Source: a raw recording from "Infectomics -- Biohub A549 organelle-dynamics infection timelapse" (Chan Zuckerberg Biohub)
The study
A collection of live A549 human lung adenocarcinoma cells carrying fluorescent reporters, imaged in 3D on a combined label-free and light-sheet microscope, uninfected or infected with a flavivirus. In this set, 4 uninfected fields and 16 Zika virus fields (MOI 5) were filmed. Nobody chose this recording for what it shows; it may be uneventful.

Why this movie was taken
It is an uninfected control field (no virus or vehicle). Left: fluorescence, green = SEC61B (endoplasmic reticulum; inferred from the plate's name and the signal, as the archive labels it G3BP1), magenta = pAL17, a viral infection reporter. From general knowledge, not the record, such sensors are anchored in the endoplasmic reticulum and move into the nucleus when cut by the viral protease. Right: label-free phase, one plane, same field. 67 frames, 30 min apart, 3 to 36 h after the other wells were infected; 0.227 µm per pixel before any reduction for display. Frames 5-6 are empty (black); phase is missing in frame 7. Fluorescence is a projection that may not span the cells' depth, at gamma 0.7 and fixed contrast; bright parts can saturate. No bleaching, drift or focus correction.

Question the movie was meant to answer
Without virus, how do the cells, the endoplasmic reticulum marker and the reporter's distribution behave over this period?

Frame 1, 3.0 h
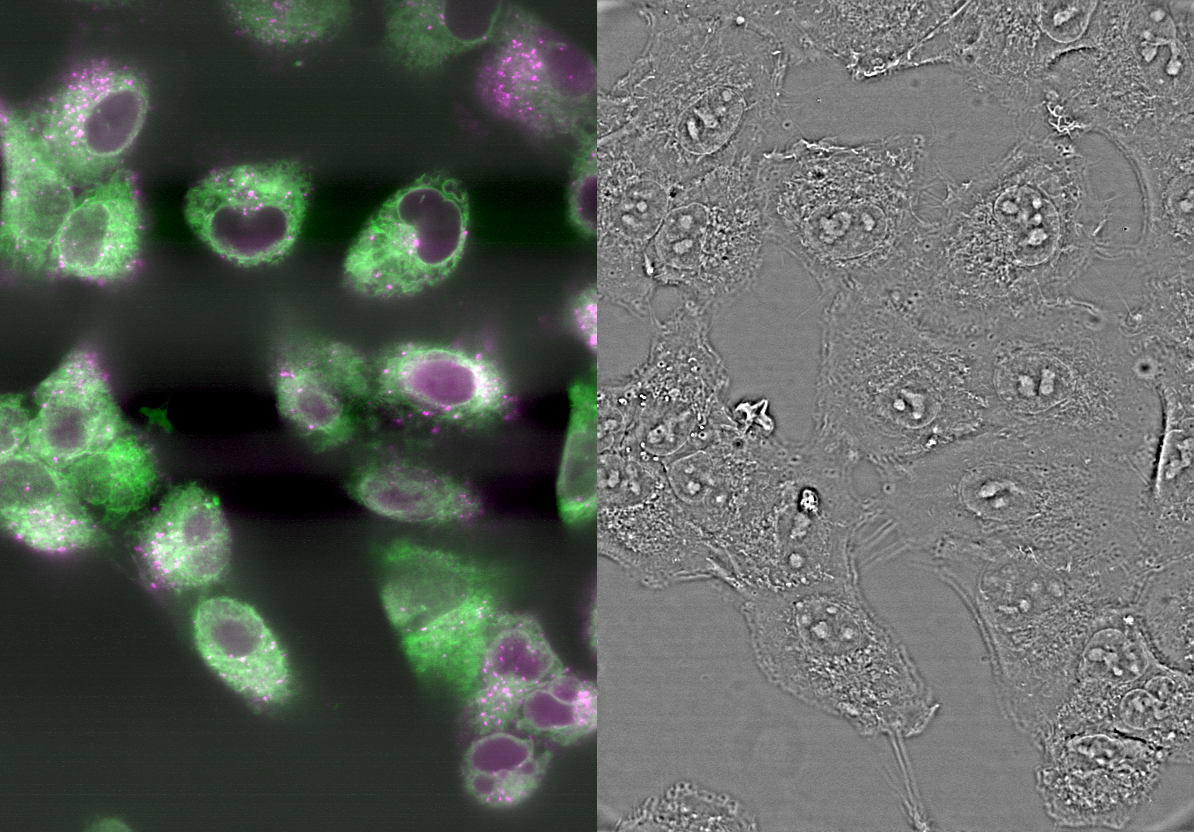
These are A549 cells, a lung adenocarcinoma line with epithelial character, growing as a loose sheet on the substrate. SEC61B belongs to the channel that passes new proteins into the endoplasmic reticulum (ER), so it marks that organelle: a network spreading through the cytoplasm and continuous with the nuclear envelope. The pAL17 reporter is probably tethered to the ER until a flavivirus protease cuts it, freeing a fragment to enter the nucleus, as in a published sensor of this kind [PMC9640912]. With no virus here, the field tests how stable ER shape and reporter location are on their own.

The cells look healthy and in interphase: they are flat and spread, their nuclei hold several prominent nucleoli, as expected of cells making many ribosomes, and thin fibres trail from one cell near open substrate, suggesting attachment or recent movement. SEC61B outlines the nuclear rims and a dense perinuclear mesh. Two nuclei are indented beside ER-rich cytoplasm, and a cluster of reporter-rich cells has lobed nuclei, some with small satellite nuclei, as chromosomally unstable tumour lines often do.

The reporter is not purely ER-like. It also sits in cytoplasmic puncta, perhaps lysosomes or aggregates, and diffusely in many nuclei, where it exceeds the SEC61B haze but stays below the surrounding cytoplasm. Without viral protease, this probably reflects a small leaked or untethered pool, so a faint nuclear signal cannot by itself signify infection.

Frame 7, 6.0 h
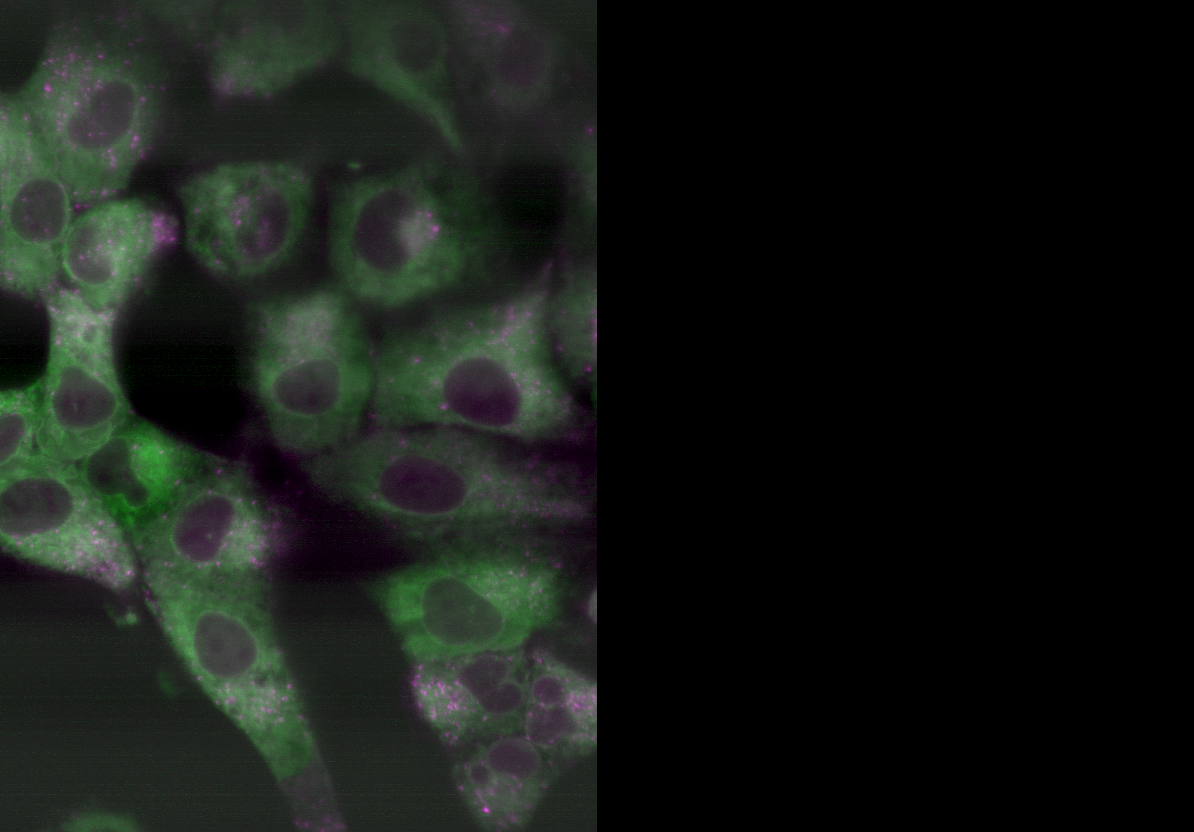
The sheet stays in interphase but is far from static: cells remodel their edges and organelles shift around their nuclei. The cell beside open substrate loses its trailing fibres by 3.5 h, supporting retraction fibres left by recent movement, and a granular neighbour reaches its tip by 4.5 h. Ruffles come and go on several margins, probably from branched actin assembly.

In one cell with an indented nucleus, reporter puncta gather in the notch between 3.0 and 4.5 h. This suggests transport along microtubules toward the centrosome, which would fit lysosomes or other endosomal compartments. In its neighbour, the notched face turns from one side of the nucleus to another, so the nucleus has probably rotated.

Nuclear reporter persists in the cells that had it, with no clear wave of new entry. At 6.0 h, both markers are dimmer and ER detail is lost abruptly after the imaging gap, so a shift in sampled depth or focus is likelier than marker loss or ER collapse, and the apparent spreading is equally unsafe to read as growth.

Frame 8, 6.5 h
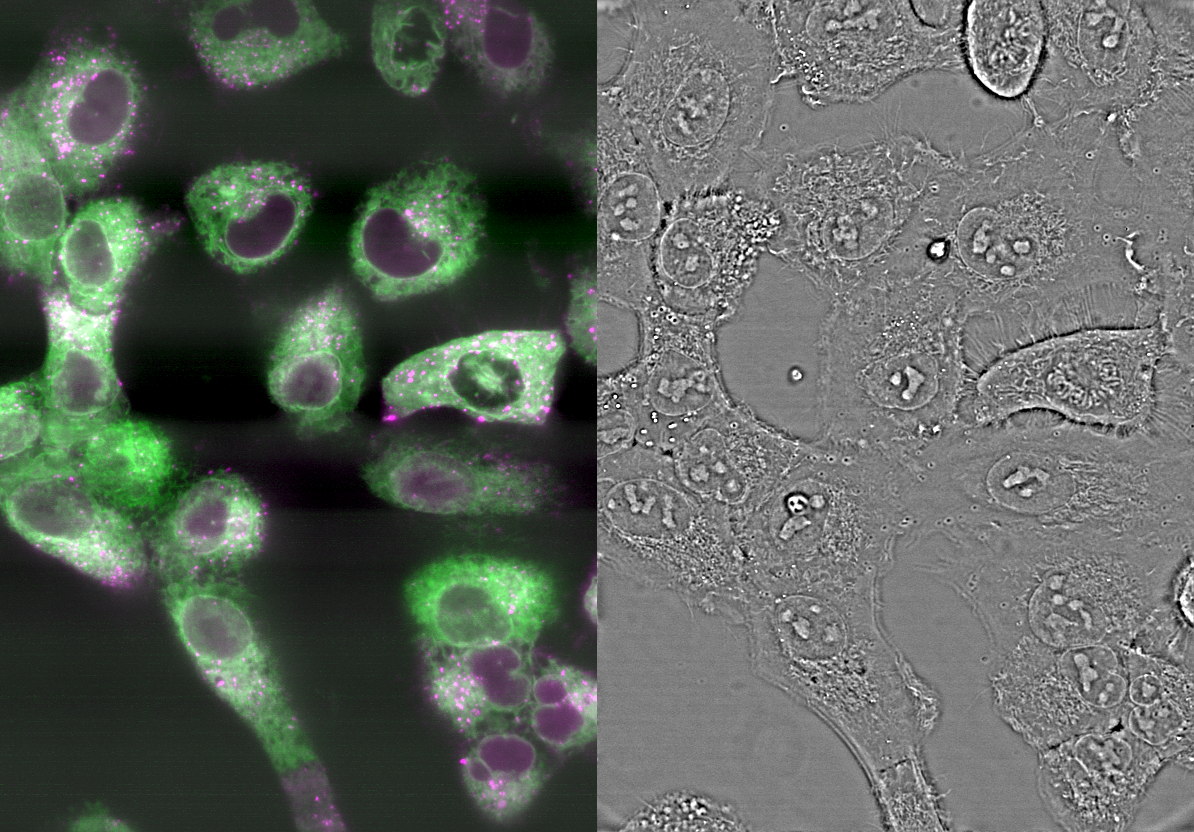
Two cells have entered mitosis, probably prometaphase. The cell in the right-centre of the sheet was spread with a reporter-filled, smooth-edged nucleus at 6.0 h. It has now pulled in its margins, leaving rows of retraction fibres attached to the substrate. Phase shows no prominent nucleoli, but radiating, rod-like structures that are probably condensed chromosomes. SEC61B-bearing membrane reaches the middle of the former nuclear area, while ER still rims the clearing, as in other mitotic cells where ER surrounds the spindle. The reporter no longer fills that area and the cytoplasm is brighter, so nuclear envelope breakdown probably let the soluble pool mix; rounding may add to the brightness. Its puncta are scattered throughout the cytoplasm.

Near the upper edge, a formerly tapered cell is now compact, with SEC61B strands crossing a similar clearing.

Elsewhere, the ER mesh and notched nuclei are sharp again, supporting a transient focus shift at 6.0 h. Division can therefore redistribute this reporter without virus.

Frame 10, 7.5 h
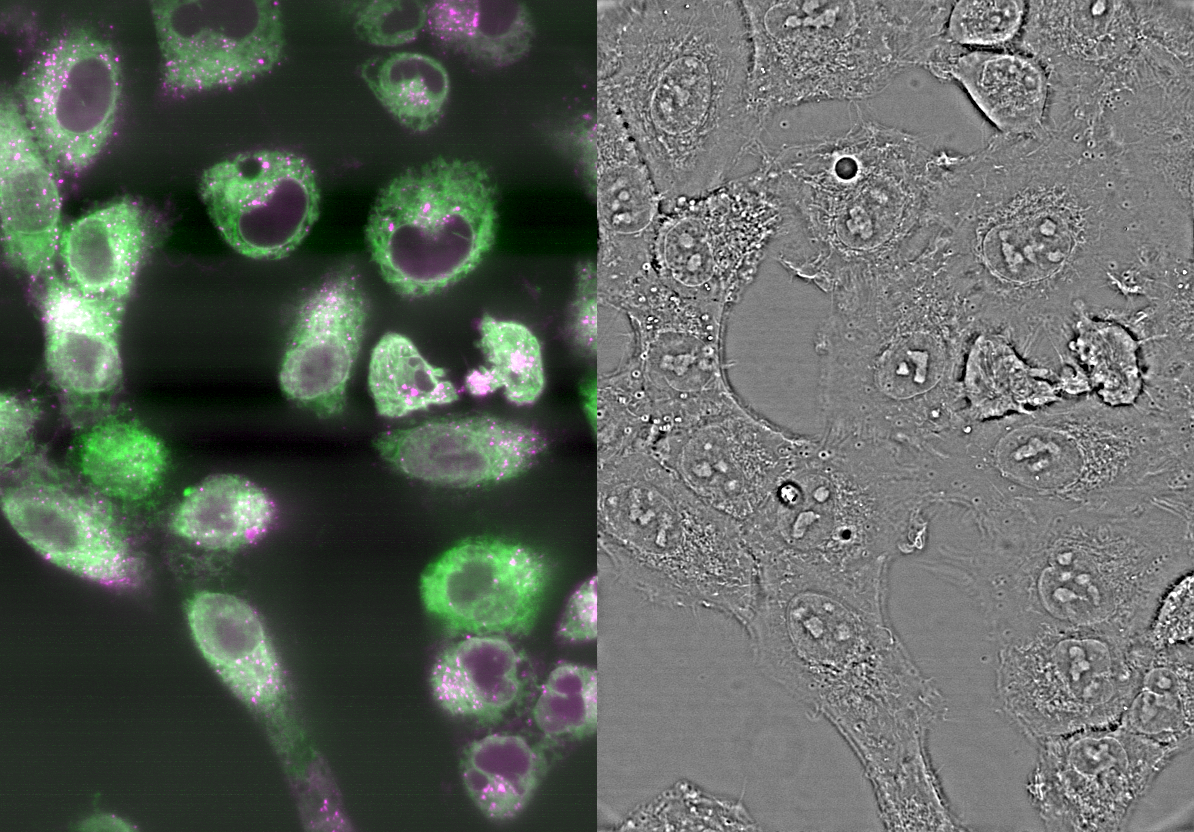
Both mitotic cells have divided, confirming the earlier reading. The upper cell led: it was pinched at the waist by 7.0 h and is now two daughters. The right-centre cell was then still round, with retraction fibres holding it to the substrate and SEC61B-bearing ER packed in layered bands around a clearing, probably the spindle and chromosomes. Within another 30 min, probably through a contractile actomyosin ring, it split into two ragged-edged daughters joined by a narrow, lumpy connection. Both inherit ER, but reporter puncta gather near that connection and in one daughter. Clustering after spindle disassembly is one possible reason. Neither shows a reporter-filled nucleus yet, so import has probably not recovered. In the lower upper-edge daughter, SEC61B rims a crescent-shaped clearing, suggesting a re-forming nucleus, with puncta beside it.

An interphase cell with a notched nucleus has gained a round vacuole that excludes ER. Its dark phase contrast suggests fluid, perhaps a large macropinosome. Other cells keep their nuclear reporter patterns.

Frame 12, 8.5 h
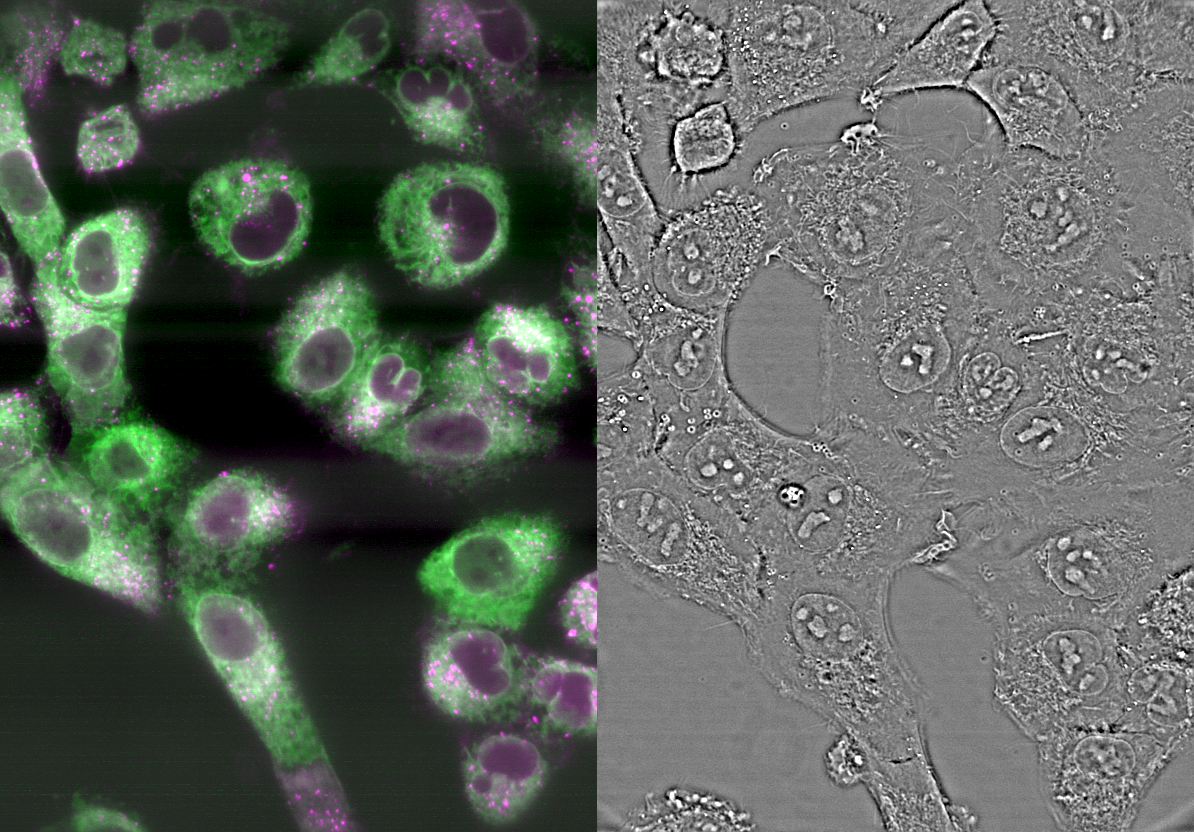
The right-centre daughters are leaving mitosis. By 8.0 h both had flattened, and SEC61B-lined nuclei already held reporter. This supports the earlier inference that import was pending, and suggests a soluble pool returned within 30 min once the envelopes resealed. At 8.5 h nucleoli are visible again and SEC61B lines deep nuclear folds, possibly because the envelope is expanding around a still-uneven chromosome mass. The upper-edge daughters are respreading too, one with a similarly lobed nucleus.

Another cell, near the upper left, has now divided. Spread with a reporter-filled nucleus at 7.5 h, it was rounded on retraction fibres by 8.0 h, its nuclear reporter lost, and is two compact daughters at 8.5 h. Uninfected cells thus both empty and refill their nuclei as they cycle.

In one interphase cell, the notch and a thin SEC61B-positive infolding turned together by roughly a quarter-turn, strengthening the case for nuclear rotation. The neighbour's vacuole had largely gone by 8.0 h, which fits a shrinking macropinosome.

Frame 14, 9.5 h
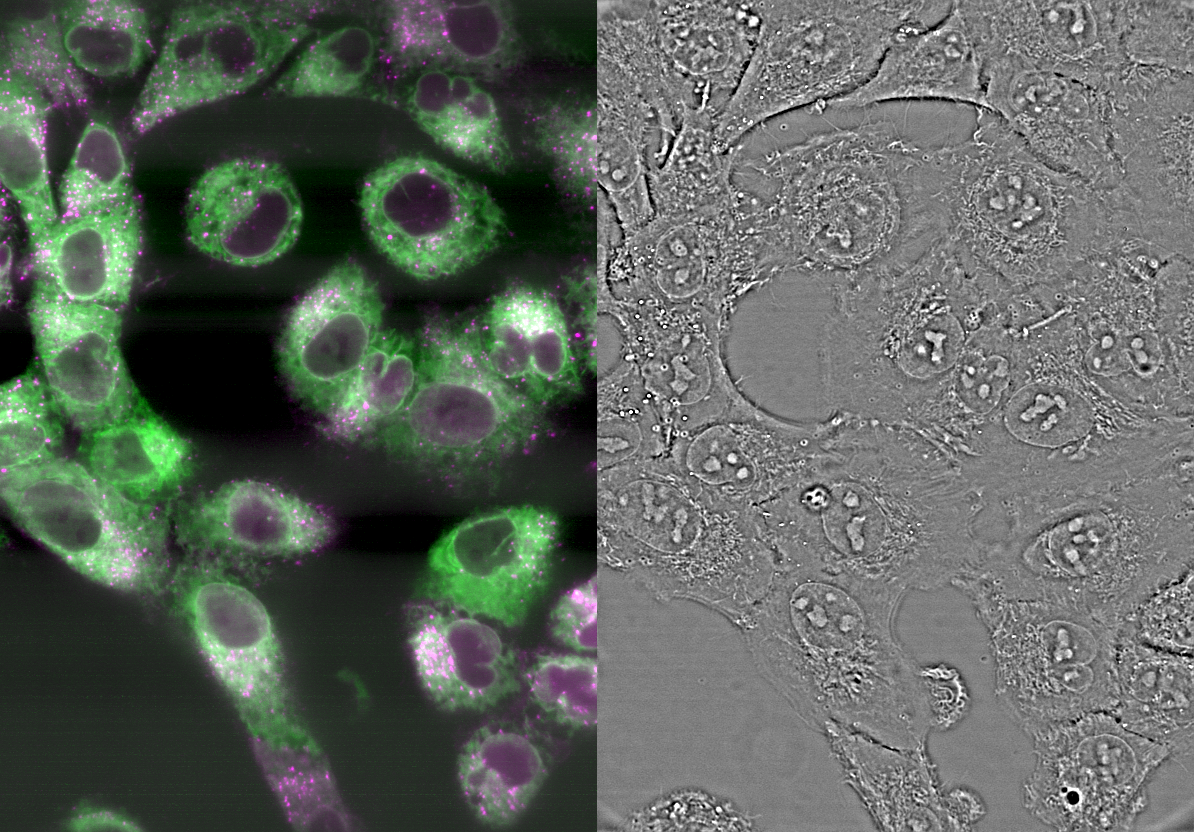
The latest division is finishing as the upper-left daughters respread and rebuild their nuclei. Both were compact at 8.5 h. By 9.0 h SEC61B encloses a nucleus in each, with reporter inside, so import returns soon after division in this pair too. By 9.5 h both are flatter, and the lower one has wedged in among its neighbours, its puncta clustered on one side of the nucleus, probably around the reassembled centrosome and Golgi region. The right-centre daughters still have deeply lobed nuclei about 1.5 h after reforming them, so these folds are not smoothed quickly, even after import recovers.

In the interphase cell with the notched nucleus, puncta pack into the notch at 9.0 h, then scatter by 9.5 h as that nuclear face straightens. Clustering is thus reversible, probably set by motor transport. Its neighbour's notch moves to another face by 9.0 h, then largely opens, leaving a thin SEC61B-positive line. This nucleus probably changes shape as well as rotating.

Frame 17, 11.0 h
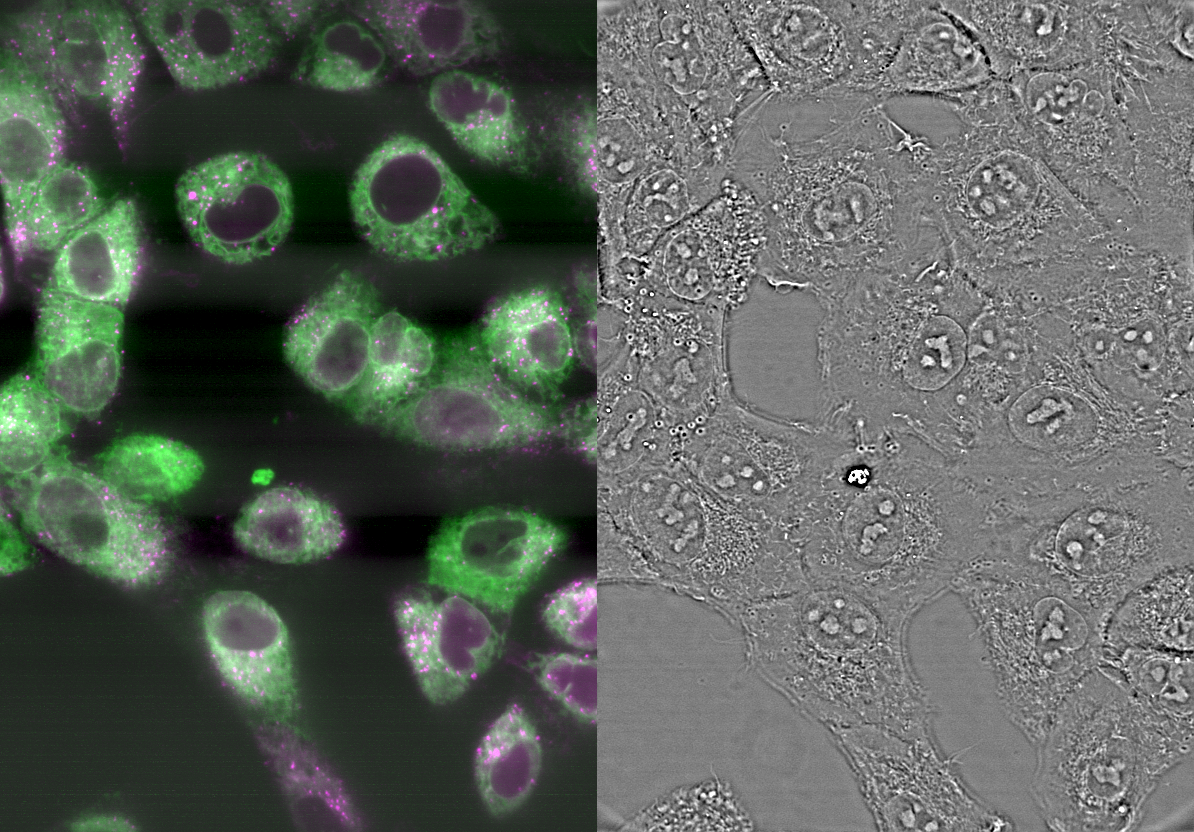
The sheet is in a migratory, interphase stretch, with no new division and no new wave of reporter entry. Along the upper edge, a cell with a taut, arched border draws it into a long tail by 10.5 h and has lost it by 11.0 h. This suggests adhesions let go under actomyosin tension, as at a migrating cell's rear. The lower upper-left daughter has shifted farther in among its neighbours.

The right-centre daughters' nuclei look less cleft, yet one seems bilobed again at 11.0 h, so smoothing is slow at best. The notched interphase nucleus keeps reorienting, and its neighbour no longer shows its infolding line.

A phase-dense body that has stayed with one interphase cell since 3.0 h, often lying over or beside its nucleus, slides to that cell's margin. It shows strong SEC61B signal at 10.5 and 11.0 h, as it briefly did at 3.0 and 7.5 h. It is probably a dead-cell fragment stuck to the cell surface, which the fluorescence captures only when it drops beside the cell into the sampled depth. Two nearby cells look compact but retain nucleoli, arguing against mitosis; altered sampling depth may exaggerate their compactness.

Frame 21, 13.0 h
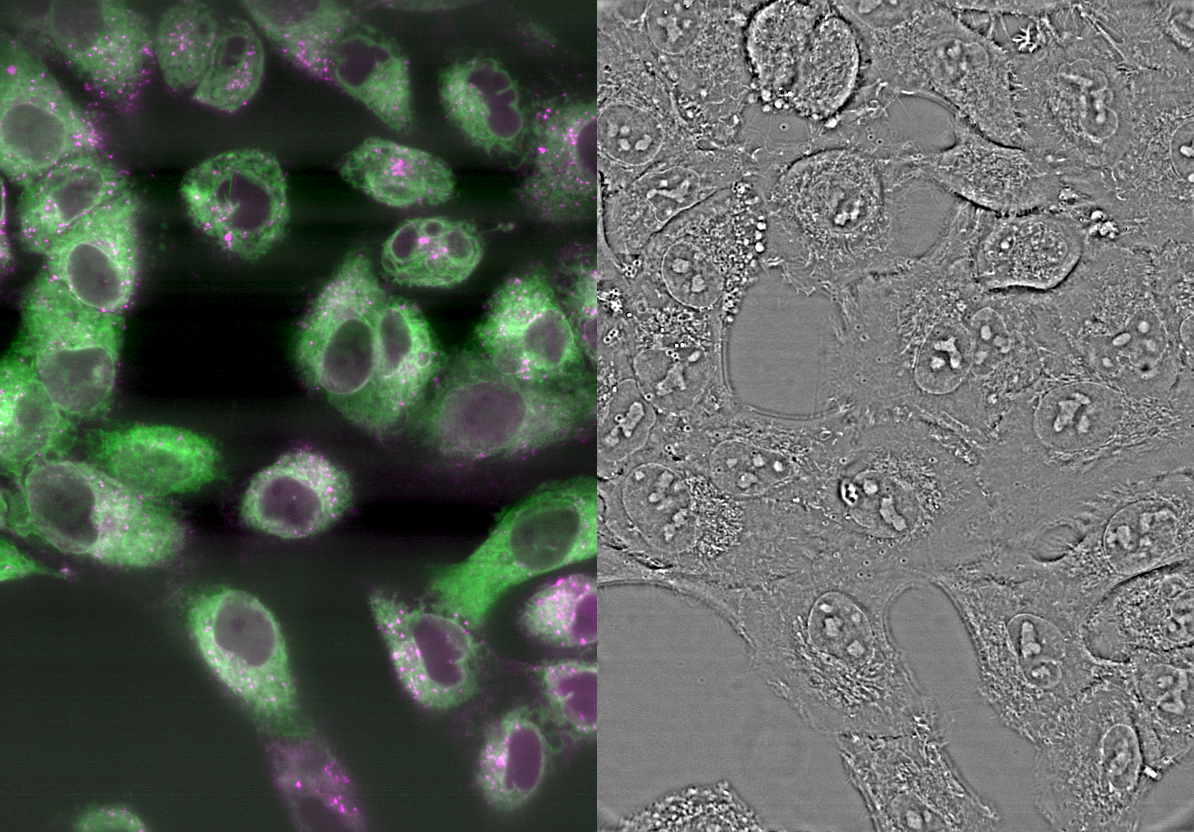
Two more cells have divided. The notched cell's neighbour is still in interphase at 11.5 h. By 12.0 h it is round, its reporter-holding nucleus replaced by SEC61B-bearing membrane in curved sheets. At 12.5 h it is pinched in two, with blebs covering both poles, probably as actomyosin pressure pushes out weakly attached cortex; puncta line the closing waist. By 13.0 h the daughters are separated by a clear border. In the lower one SEC61B outlines several nuclear lobes with puncta between them, matching the uneven re-formation seen earlier. The upper-edge cell keeps similar time: its border is already angular at 11.5 h, it is round at 12.0 h, cleaving at 12.5 h and two compact daughters by 13.0 h.

The phase-dense body moves back from its cell's margin toward the nucleus. Its SEC61B signal fades between 11.5 and 12.5 h, but its phase outline keeps its size and contrast. The same body has lost and regained signal before while riding on this cell, so leaving the sampled depth is likelier than being engulfed and digested.

Thin SEC61B-positive infoldings now cross the notched nucleus, which retains nucleolus-like bodies.

